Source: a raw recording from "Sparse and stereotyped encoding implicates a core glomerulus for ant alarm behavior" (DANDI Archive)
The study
The authors image odour-evoked calcium responses in the antennal lobe, the brain's first smell centre, of living clonal raider ants (Ooceraea biroi). They ask how alarm pheromones are represented across glomeruli and how alike this is between individuals. The collection covers alarm pheromones, general odorants and a paraffin oil control.

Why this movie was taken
It is one of many recordings, not chosen for what it shows. A worker 92-99 days into adulthood received the alarm pheromone 4-methyl-3-heptanol (12%) from 2.3 to 7.3 s. Olfactory sensory neurons express GCaMP6s (ObirOrco-QF2, 15xQUAS-GCaMP6s), brighter when calcium rises. Two-photon imaging of the right antennal lobe; up is lateral, right anterior, though the picture may be rotated or mirrored. Left: fluorescence, dim planes brightened. Right: largest rise (dF/F) among the planes over the first two volumes, black 0% or less to white +150%; falls are not shown. Maximum projection of 8 of 33 planes, 15 µm apart, 35-140 µm deep, so depth is lost. 40 volumes, 0-47.18 s, about 1.2 s apart; 0.385 µm per pixel. Sideways movement was corrected, but not bleaching; movement or depth drift can cause speckle, patches or bright edges at right.

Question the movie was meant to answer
Does fluorescence in the antennal lobe change around the odour pulse, and if so where, when and for how long?

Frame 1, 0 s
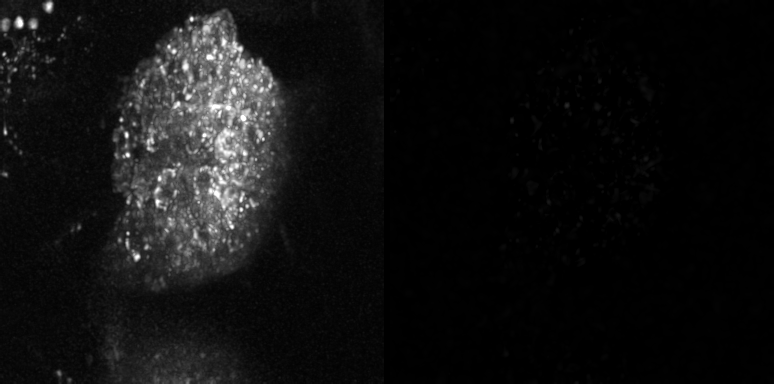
The antennal lobe is at rest, about 2 s before the alarm pheromone arrives. It is the ant's first olfactory relay: sensory neurons in the antenna send axons here, and from work in ants and other insects, neurons sharing a receptor converge on the same glomerulus, where they synapse onto projection neurons and local interneurons. Clonal raider ants have roughly 500 glomeruli, packed into this oval neuropil. GCaMP6s sits in the Orco-expressing sensory neurons, so the signal should report mainly calcium in their axons and terminals, not the output of the lobe.

The terminals already fluoresce as dense puncta, and some outline ring-like profiles with dimmer cores, probably individual glomeruli whose sensory axons end mostly in the outer shell. Because planes are superimposed, many glomeruli overlap. This brightness mixes sensor abundance with resting calcium, so a brighter terminal is not necessarily more active. The dF/F map is almost black, with only faint scattered specks, as expected when this volume is part of its own baseline.

Odorant binding should open Orco-containing receptor channels, drive spikes and admit calcium at the terminals. The test is whether 4-methyl-3-heptanol does so in a few glomeruli or many, and how long it lasts.

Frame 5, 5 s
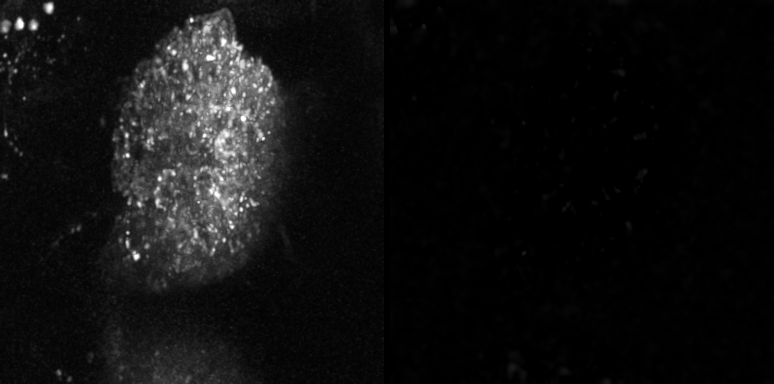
The sensory terminals show no clear calcium rise yet, although the pheromone valve has been open for about 2.7 s. The dF/F map stays almost black across the lobe. The faint, short specks at 4 and 5 s are scattered, no stronger than those at rest, and fill no glomerulus-sized patch, so small tissue movement or noise could explain them. The ring-like profiles and bright puncta keep their arrangement.

GCaMP6s usually responds to a spike burst within a few hundred milliseconds, so the sensor alone should not hide a strong response this long. Odour may still be travelling to the antenna, or the few neurons tuned to 4-methyl-3-heptanol may end in glomeruli between the sampled planes. A weak response could also be lost in the noise. A broad, strong activation of the lobe is not seen so far.

The neuropil looks slightly dimmer than at the start, which bleaching could produce; the map cannot show any suppression of resting calcium.

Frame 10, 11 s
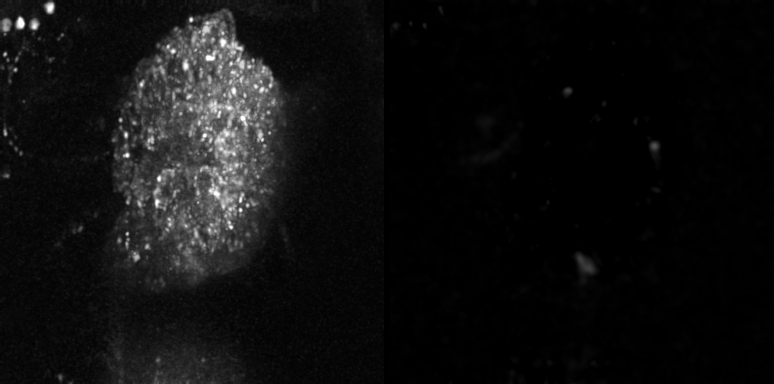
A few sites in the lobe now take up calcium while most of the neuropil shows no clear rise, a pattern that fits sparse sensory input. Around 8 s a spot appears at the anterior margin and a larger patch at the medial edge. The patch, about 10 µm long and so roughly glomerulus-sized, reaches its maximum by 10 s, and the fluorescence itself brightens there; the anterior spot is still climbing at 11 s. They start just after the valve shuts, but odour needs time to reach the antenna: with this olfactometer design, responses usually follow the first five volumes (PMC11265976). A few receptor classes therefore probably bind 4-methyl-3-heptanol.

Depth drift is the alternative, since the bright bodies outside the lobe and a faint arc at or beyond its posterior edge also light up in the map. However, the ring-like glomerulus and the puncta beside the anterior spot keep their arrangement between 7 and 8 s. In a second recording of this ant with the same odour, both sites lit up at the same places and in the same volume, without the arc or the outside bodies.

A smaller spot in the probable lateral half jumped on earlier, at 6 s during the pulse, and still holds most of its strength at 11 s. It did not recur in that second recording, and nearby puncta changed in the same volume, so it is the least secure of the three.

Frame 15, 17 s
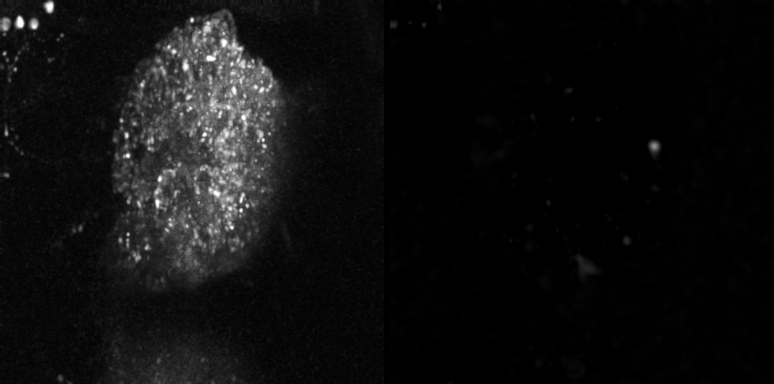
The two late-starting sites part ways 5 to 10 s after the pheromone valve closed: sensory input at the anterior margin keeps building while the medial patch is already declining. The anterior spot grows rounder and stronger throughout and reaches its maximum at about 17 s, near 85% above baseline. The puncta beside it stay in place, so calcium accumulating in one small group of terminals explains it better than a displaced bright punctum. GCaMP6s usually falls within a few seconds once firing stops, so this site needs lingering odour or continued firing.

The medial patch fades by about a third and its bright area shrinks by about half, as expected when firing slows and terminals pump calcium out. The small lateral spot holds to about 13 s, weakens by 15 s and is faint at 17 s. The posterior arc at or beyond the lobe's edge fades over the same period, so for the lateral spot partial recovery from movement remains a good alternative.

The ring-like glomerulus keeps its position and shows no clear activation. No broad delayed recruitment of glomeruli appears, which fits the sparse alarm pheromone responses reported in this ant (PMC11265976).

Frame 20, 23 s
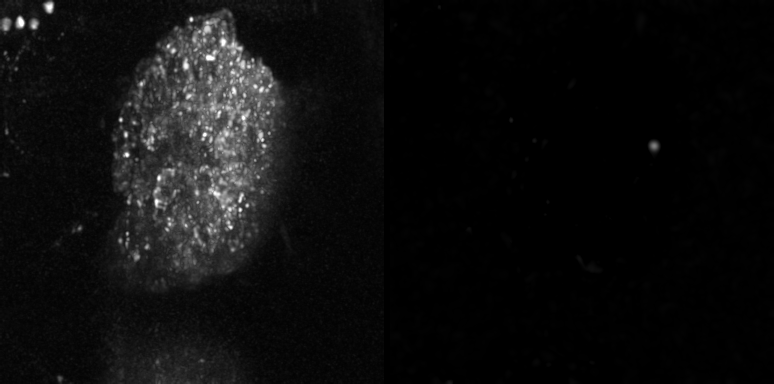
The lobe is settling back toward baseline, 11 to 16 s after the pheromone valve closed, and no new glomerulus is recruited. The small lateral spot is a trace at 18 s and has effectively gone by 23 s. The medial patch keeps shrinking until only a faint remnant is left, having declined over about 13 s since its maximum. That is longer than GCaMP6s alone usually takes, so residual odour or continued firing probably kept these terminals active. In the second recording of this ant the patch followed nearly the same time course, which chance movement would not readily reproduce.

The spot at the anterior margin is the strongest site and has passed its peak, dropping only slightly by 23 s. Its terminals therefore outlast the medial ones, although both started together. The receptors or axons feeding this site may switch off more slowly, or respond to lower odour concentrations and so stay driven while the pheromone clears; the recording cannot tell which. The ring-like glomerulus stays unchanged, and the neuropil as a whole continues to dim, probably by bleaching.

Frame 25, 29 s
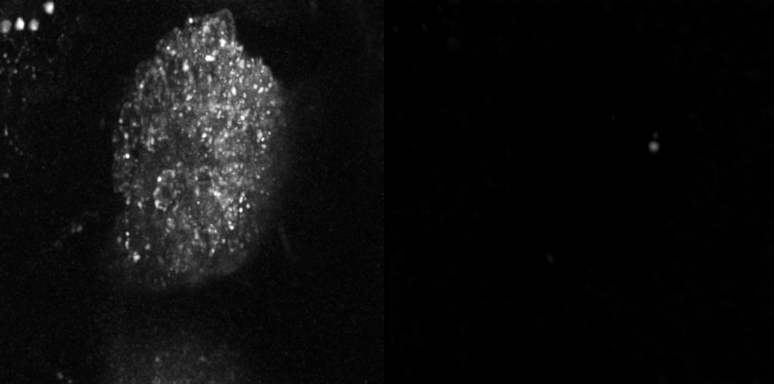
The lobe has almost returned to its pre-odour state, 16 to 22 s after the pheromone valve closed, and no new glomerulus has become active. The medial patch is gone by about 25 s, so calcium in those terminals is back at baseline. A faint speck that appears at 24 s and remains lies about 13 µm posterior to it, at a site that was silent while the patch was active. It is therefore not a remnant of the response, and it is small and weak enough for slight tissue movement to explain.

Only the anterior-margin spot still stands out, and it dims slowly. The weak specks beside it come and go, so they do not show activity spreading to neighbouring terminals. Brief odour drive alone should have let these terminals clear their calcium by now, so odour lingering at the antenna, slow receptor shut-off or persistent firing in one small group of axons is probably holding it up. The ring-like glomerulus keeps its sharp outline and shows no rise, so sensory input there appears unchanged.

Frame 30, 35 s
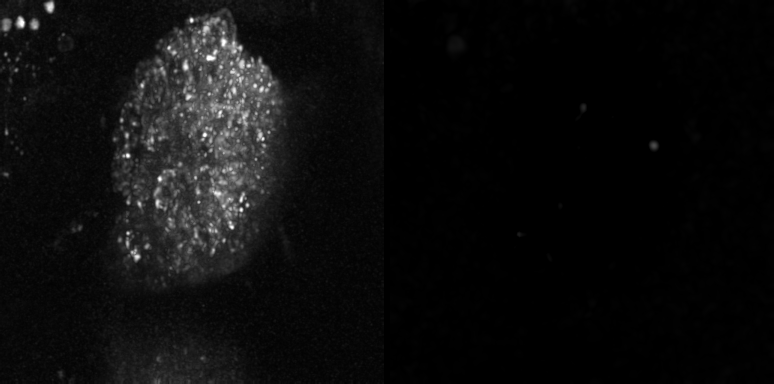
The sensory terminals remain near baseline 22 to 28 s after the pheromone valve closed, and the small new signals look more like slow tissue drift than renewed odour input. A tiny spot in the lateral half of the lobe grows from 31 to 35 s, and a fainter speck appears at 34 s in the posterior-medial part, where neighbouring puncta also brighten together. Neither fills a glomerulus.

Over the same seconds, a faint rounded profile outside the lobe lights up in the map and gains a clearer outline. It may be a cell body, but not that of a sensory neuron, since those somata lie in the antenna. Its emergence alongside the new spots suggests a common depth shift, although spontaneous calcium in a few axons remains possible.

The anterior-margin spot is now clearly declining, to about half of its peak by 35 s, as expected if the terminals that responded after the pulse are slowly clearing calcium. The ring-like glomerulus softens a little at 34 to 35 s but shows no rise, which also favours movement over activation.

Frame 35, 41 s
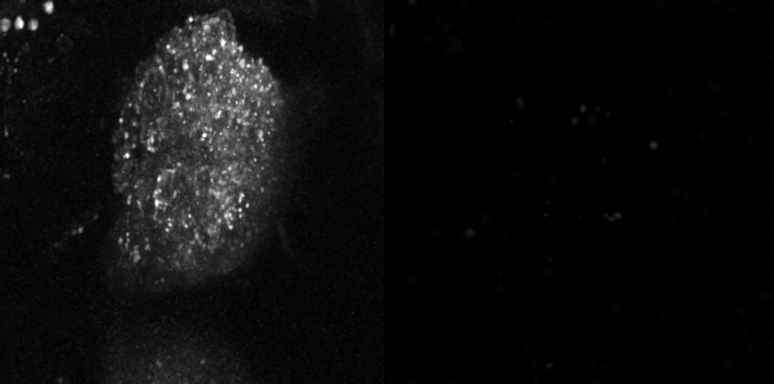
The lobe shows another scatter of small brightenings 28 to 34 s after the valve closed, more likely from tissue moving through the imaged planes than from renewed pheromone input. The lateral spot persists, with a short tail that varies between volumes, while several specks appear together at 41 s around it, near the posterior-lateral edge and in the anterior-medial puncta. A thin process beyond the posterior edge lights up in the same volume, and sensory input to a few glomeruli would not readily explain that spread.

Changes in opposite directions support movement: the posterior-medial cluster that brightened around 34 s dims, as does its map speck, while the ring-like glomerulus and an oval profile in the posterior-lateral lobe sharpen. The rounded profile outside the lobe fades by 41 s. Spontaneous firing in single axons could add to this, but no glomerulus fills in.

The anterior-margin spot falls to about a third of its peak. Since 17 s it has lost about twice as large a share of its fluorescence as the surrounding lobe, so bleaching alone does not explain the decline; calcium leaving these terminals does, with drift perhaps adding to it.

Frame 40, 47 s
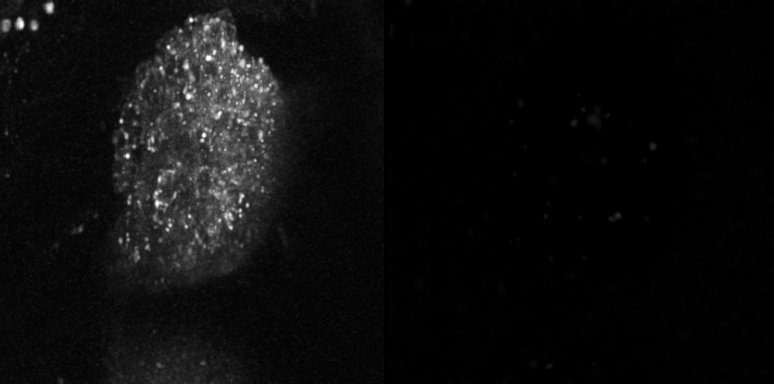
The sensory terminals end the recording close to baseline, 34 to 40 s after the valve closed, with one late local rise that is more likely drift or spontaneous activity than a response to 4-methyl-3-heptanol. A weak, diffuse patch emerges among the specks in the lateral half of the lobe at 42 s, is clearest from 44 to 46 s and weakens at 47 s. It is broader than the nearby spots, so calcium in part of one glomerulus is possible. However, a thin curved outline just posterior to it sharpens over the same seconds while the oval posterior-lateral profile softens, as expected if tissue is shifting in depth.

The anterior-medial puncta hold their weak signal, and the ring-like glomerulus shows no rise. The anterior-margin spot levels off at roughly a third of its peak, so it has not fully recovered. No broad pheromone response was detected. The best candidates for odour-driven input remain the medial patch and the anterior-margin spot, which began together just after the valve closed and did so again in another recording of this ant; the 6 s lateral spot is less secure. Activity between planes cannot be ruled out.

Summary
The antennal lobe receives axons from olfactory sensory neurons in the antenna. In insects, neurons sharing a receptor generally converge on one glomerulus, so an odour should appear as calcium rising in the terminals of particular glomeruli. Here GCaMP6s reports that sensory input, not the lobe's output.

At 0 s the resting terminals formed dense puncta, some outlining ring-like glomeruli. During the valve pulse (2.3 to 7.3 s) most showed no detectable rise; only a tiny lateral spot appeared, at 6 s, fading by 17 to 23 s. At about 8 s a spot at the anterior margin and a larger patch at the medial edge came on together. The patch was strongest around 10 to 11 s and nearly gone by 23 s. The anterior spot kept rising to about 17 s, near 85% above baseline, then declined to about a third of that by the end. Small rises at 31 to 47 s came with changes in tissue outlines, so drift probably explains many of them. Overall lobe fluorescence fell by about a third, probably mostly through bleaching.

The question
The movie answers this largely. Fluorescence rose locally after the odour pulse, with no broad activation of the lobe. The best candidates are the medial patch (8 to about 23 s, about 10 µm long) and the anterior-margin spot (8 s to the end, peaking near 17 s). Both started about 6 s after the valve opened, which fits delayed odour delivery: with this olfactometer design, responses usually follow the first five volumes (PMC11265976). In a second recording of this ant with the same odour, both sites lit up in the same volume and followed nearly the same time course, and puncta beside the anterior spot stayed in place. A sparse pheromone response is therefore likelier than depth drift, although a posterior arc and bodies outside the lobe also brightened here. A movement triggered by the odour is not fully excluded without a paraffin oil trial. The 6 s lateral spot did not recur and remains doubtful. Suppression and activity between planes cannot be judged.

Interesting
1. Two sites that start together last very differently: the medial patch fades within about 15 s, while the anterior spot peaks near 17 s and is not back to baseline at 47 s. Their receptors may differ in affinity or shut-off, with lingering odour driving the more sensitive one. Confidence is fairly good for the time courses, which repeated in a second recording, but low for the cause. An odour sensor at the antenna, a range of concentrations and a calcium-insensitive reference fluorophore would separate these.

2. Some glomeruli have bright rims and dim cores. Orco-positive axons may end mainly in the shell, leaving the core to projection neurons or interneurons. The ring is clear at 0 and 23 s, but that interpretation is only moderately secure in a projection. Single-plane stacks with labelled projection neurons and synapses would test it.

3. Bright round bodies and puncta lie outside the lobe. Sensory neuron somata are in the antenna, so these may be other cells expressing the reporter, or autofluorescent tissue. That they lie outside the lobe is fairly certain; their identity is not. Imaging ants without GCaMP, and anti-GFP staining with neuronal, glial and tracheal markers, would tell.

